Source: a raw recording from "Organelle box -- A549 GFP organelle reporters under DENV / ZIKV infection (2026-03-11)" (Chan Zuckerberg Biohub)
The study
Live A549 human lung adenocarcinoma cells, each well carrying one GFP-tagged organelle marker, were imaged in 3D by spinning-disk confocal in two uninfected wells, a Dengue virus well and a Zika virus well. The collection allows one marker to be compared across these conditions.

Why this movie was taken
It is one of 9 Zika fields (well D1) with this marker; 9 Dengue and 18 uninfected fields match it in layout and contrast. Left: GFP-MAP1LC3B, a marker for autophagosomes, as a maximum projection that may not span the whole cell depth (gamma 0.7; brightest parts can saturate). Right: label-free phase, one plane. Scale 0.353 µm per pixel. There are only 4 frames, at 0, 6, 12 and 18 h after the first; filming began a few hours after virus was added, and the exact delay and dose are not given. No channel shows which cells are infected. Cells can move, divide or detach unseen between frames. Bleaching, drift and focus are uncorrected. Fields of one well may overlap and are not independent replicates. The field was not chosen for its content and may be uneventful.

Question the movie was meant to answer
In a well given Zika virus, do the GFP-MAP1LC3B signal and the cells' number, shape or arrangement change over 18 h, and if so how?

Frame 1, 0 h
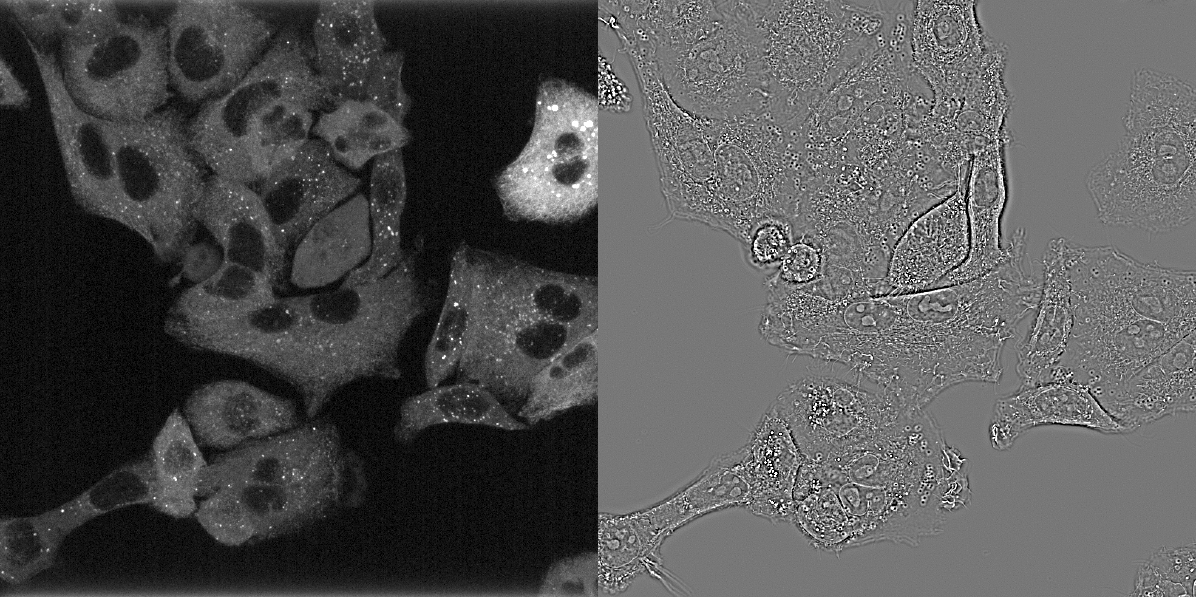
These A549 lung epithelial cells carry GFP-MAP1LC3B, a reporter of autophagy. Soluble LC3 is spread through the cytosol; when a cell builds an autophagosome, LC3 is attached to lipid on its membrane, gathering into a punctum that normally disappears after fusion with a lysosome. Zika virus replicates on remodelled ER, and in other cell types it has been reported to induce autophagy and also to disable ER-phagy. The experiment asks whether the LC3 pool shifts as infection proceeds. More puncta could mean faster formation or blocked clearance, and nothing here marks infected cells.

At this point, a few hours after virus addition, most cells look to be in a basal state: diffuse cytosolic LC3, darker nuclei and scattered small puncta, in spread cells joined into islands. Cells differ already. Narrow cells at island edges hold many distinct puncta, while one isolated cell is much brighter with large LC3 bodies, perhaps from high reporter expression, aggregation or enlarged autophagic compartments. One lens-shaped cell has almost no puncta and no clear nuclear exclusion, with strong phase edges; it may be entering mitosis, when the nuclear envelope opens. Two small, rounded, granular cells nearby may be dying or loosely attached. Several cells appear binucleate. None of this can yet be attributed to Zika.

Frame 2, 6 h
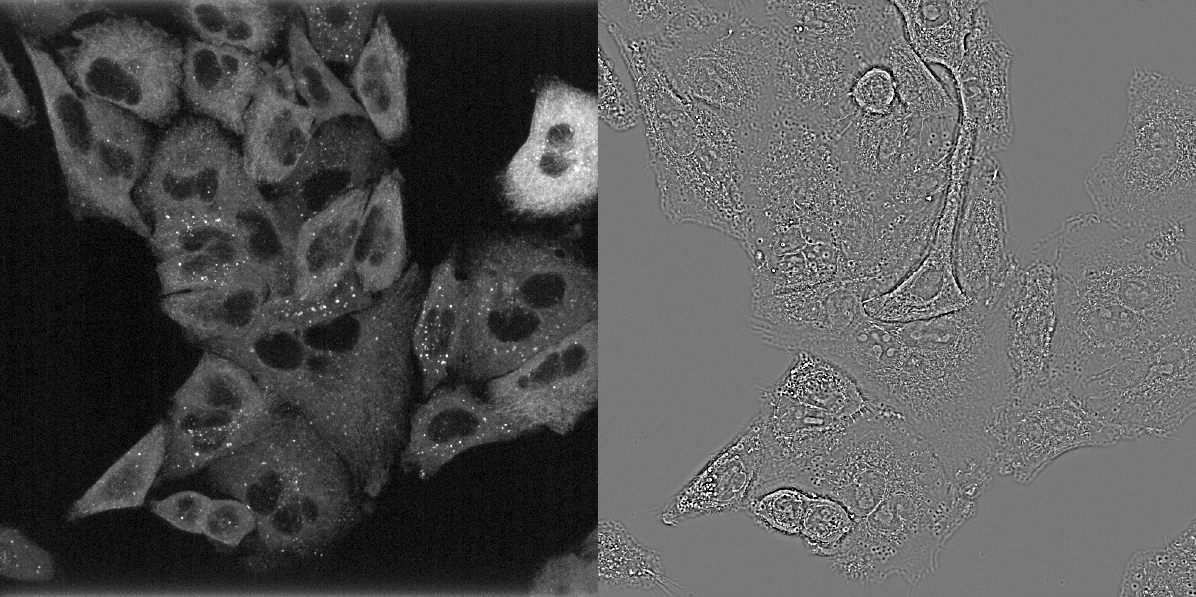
The autophagy reporter shows no shift shared across the field: outside the very bright cell, puncta per cell area are as frequent as at the start, and the stronger ones slightly rarer. Meanwhile the cells keep moving and probably dividing. The lens-shaped cell has been replaced by two smaller neighbours with clear nuclei, fairly even cytosolic LC3 and few strong puncta. Their pairing and re-formed nuclei support the mitosis reading; in other cells autophagosome formation is repressed during mitosis and resumes afterwards (PMC7138195), so newly divided cells could still hold few. The six-hour gap hides the event. A small joined pair in the lower island may also be new daughters. That island has spread against the large binucleate cell, closing the gap, and a rounded, refractile cell now sits on the upper island, mitotic or loosely attached.

Puncta remain concentrated in particular cells, including the narrow ones and the foot of a long cell stretched across the upper island. The very bright isolated cell has lost most of its large LC3 bodies, from about fourteen above 1 µm² to four, but kept its diffuse signal, which argues against permanent aggregates; clearance, dispersal or a shift out of the imaged depth could explain it. The two rounded cells have left their place, perhaps detached. Nothing here yet points specifically to Zika.

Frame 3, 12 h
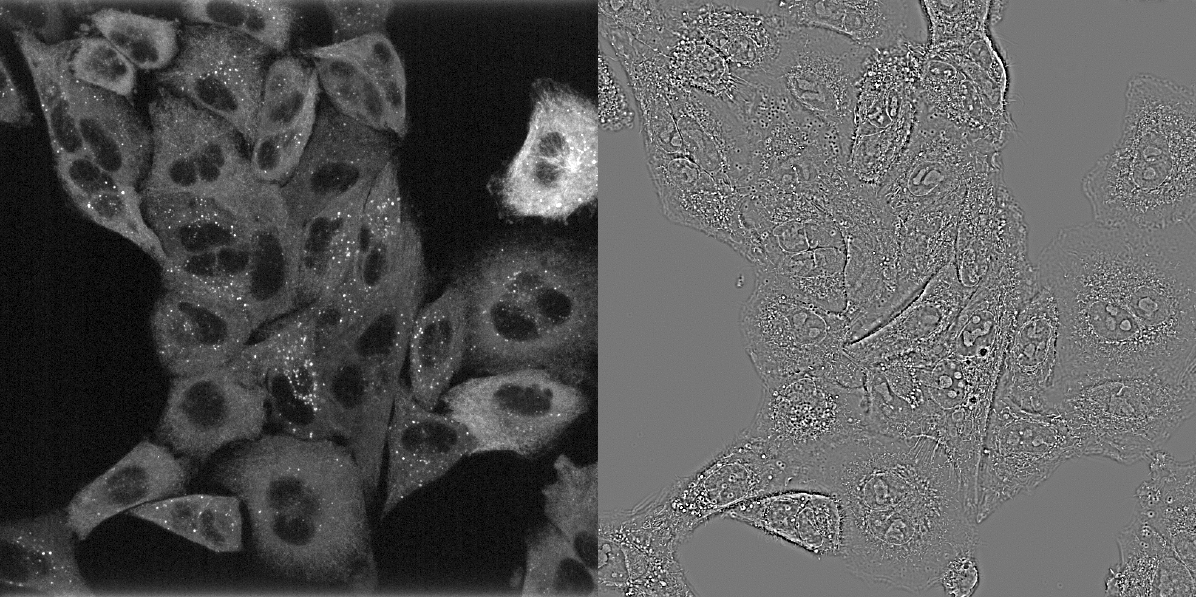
Strong LC3 puncta have become more frequent in the central island, by about 60% per cell area, while the rest of the field rises much less, so the response is local and cell by cell. Toward the island's base many puncta crowd into an indentation of one nucleus, though an overlapping neighbour, perhaps the punctate long cell, might own some of them. In other cells dynein carries autophagosomes along microtubules toward lysosomes near the centrosome (PMC4906411), so this may mark a collection site. Zika replication compartments also gather beside the nucleus, but faster formation, slower clearance or simple transport could each give this picture, and nothing shows that this cell is infected.

Other cells argue against a uniform block in clearance: a compact cell at a free edge keeps even LC3 with few puncta, and the large spread cell at the island's base, if it is the same cell, has lost most of its own. In the very bright cell, fibrous LC3 now converges beside the nuclei, probably soluble reporter along microtubules rather than new autophagosomes.

Division probably continues: where one spread cell lay at the top of the upper island, two smaller, brighter cells adjoin, and nuclei at the island's outer edge have increased from two to about four. The long cell no longer straddles the island, the rounded cell on top has gone from view, and the small lower pair stays joined in one wedge. Widespread vacuolation is absent.

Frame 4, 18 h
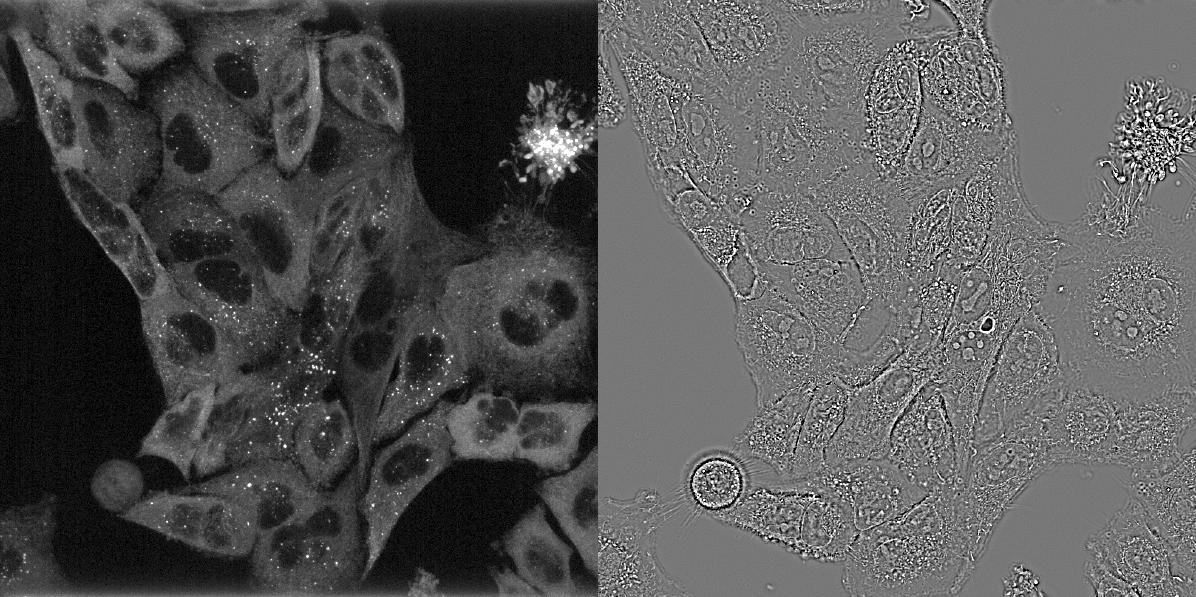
The field now holds both cell death and probable divisions. The isolated cell with the brightest LC3 has shrunk to less than half its imaged area as a blebbing mass, leaving thin retraction fibres toward its neighbour. Actomyosin contraction that drives blebs off a detaching cortex suggests apoptosis. GFP persists in the blebs, so the cell has not fully lysed; its bright bodies may be condensed cytoplasm rather than new autophagosomes. Zika, reporter overexpression or chance could have killed it, but wild-type A549 cells given a low Zika dose kept their cover for six days elsewhere (PMC7349056), so one early death is weak evidence of infection. Smaller blebbed material at the margin of the view may be a second dying cell.

Meanwhile, the compact free-edge cell has become two adjoining cells with similar even LC3, probably daughters. A smooth sphere about 18 µm across, beside the small wedge-shaped pair, lacks puncta and nuclear exclusion but is held by retraction fibres; it is probably in mitosis.

Puncta stay heterogeneous. The narrow cell, if it is the same one, has spread and holds more of them, roughly in step with its area, while the nuclear-cleft cluster gives way to scattered puncta nearby, weakening the idea of a stable collection site. Strong puncta are as frequent across the field as at 12 h, without a further rise, and attribution to Zika needs the uninfected fields.

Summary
GFP-LC3 reports a balance: cells lipidate cytosolic LC3 onto forming autophagosomes as puncta and lose puncta when those compartments fuse with lysosomes. Throughout the movie, the A549 cells held mostly diffuse LC3, with puncta unevenly divided between neighbours. At 0 h narrow edge cells were rich in puncta, and one isolated bright cell carried large LC3 bodies, mostly gone by 6 h. By 6 h a smooth lens-shaped cell had been replaced by two smaller cells, probably daughters, and more probable daughters appeared in the upper island by 12 h. Strong puncta became more frequent in the central island by 12 h, including a cluster in one nuclear cleft. By 18 h that cluster had given way to scattered puncta, while other cells stayed nearly free of them.

The islands meanwhile spread, gained cells and merged, cell cover rising from about 53% to 69%; the lower group joined by 6–12 h and the right-hand group was broadly bridged by 18 h. At 18 h the bright cell was blebbing and dying, another cell had rounded up, probably in mitosis, and one free-edge cell had probably divided.

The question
Partly answered. LC3 changes, but mainly cell by cell. Outside the very bright cell, diffuse signal and the density of all detectable puncta stay nearly level, but the brightest puncta rise from about 33 to 45 per 10,000 µm² of cell, mostly in the central island after 6 h. The same measure rises between 0 and 18 h in two other Zika fields (32 to 57, 36 to 65) and falls or stays flat in three uninfected fields (32 to 18, 38 to 36, 31 to 31). This hints at an effect in the Zika well, but the Zika fields share one well and may not be independent, the uninfected fields come from two wells, and focus and crowding are uncorrected.

Cell number appears to increase through probable divisions (6, 12 and 18 h), although migration across the field edge also contributes. One clear death and a possible second appear at 18 h, without widespread rounding, vacuolation or loss; uninfected islands spread and merge too. The movie cannot say whether Zika caused any of this, since infected cells are unmarked and puncta cannot separate formation from blocked clearance. Counts per cell across all fields and replicate wells, with infection staining, are needed.

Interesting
1. The brightest cell lost most of its large LC3 bodies by 6 h, showed fibrous LC3 converging beside its nuclei at 12 h, and was blebbing by 18 h. High reporter load, infection or unrelated stress could have led to its death. The death is clear, the cause unknown. Frequent imaging with a caspase reporter and later Zika envelope staining, comparing bright and dim cells, would help.

2. Cells thought to be entering or leaving mitosis carry few strong puncta (0, 6 and 18 h), and a rounded cell without nuclear exclusion in an uninfected field looks the same, so division stage may explain part of the variation without any virus. Confidence is moderate for mitosis, low for the link to autophagy: others report repressed autophagosome formation in mitosis (PMC7138195) or fewer puncta despite active flux (PMC5129964). A chromatin or FUCCI marker with ATG13 or WIPI2, which report new autophagosomes more directly, would test it.

3. Puncta crowded into a nuclear cleft at 12 h and were dispersed nearby at 18 h. This could be temporary dynein-driven collection near the centrosome, or LC3 near a viral replication site: in Zika-infected A549 cells, replication vesicles cluster on one side of the nucleus at the microtubule-organizing centre, in about 80% by 24 h (PMC13288479). Confidence is low because cell identity is uncertain over six hours. Minute-scale imaging with centrosome and lysosome markers, then staining for double-stranded RNA, would distinguish these.

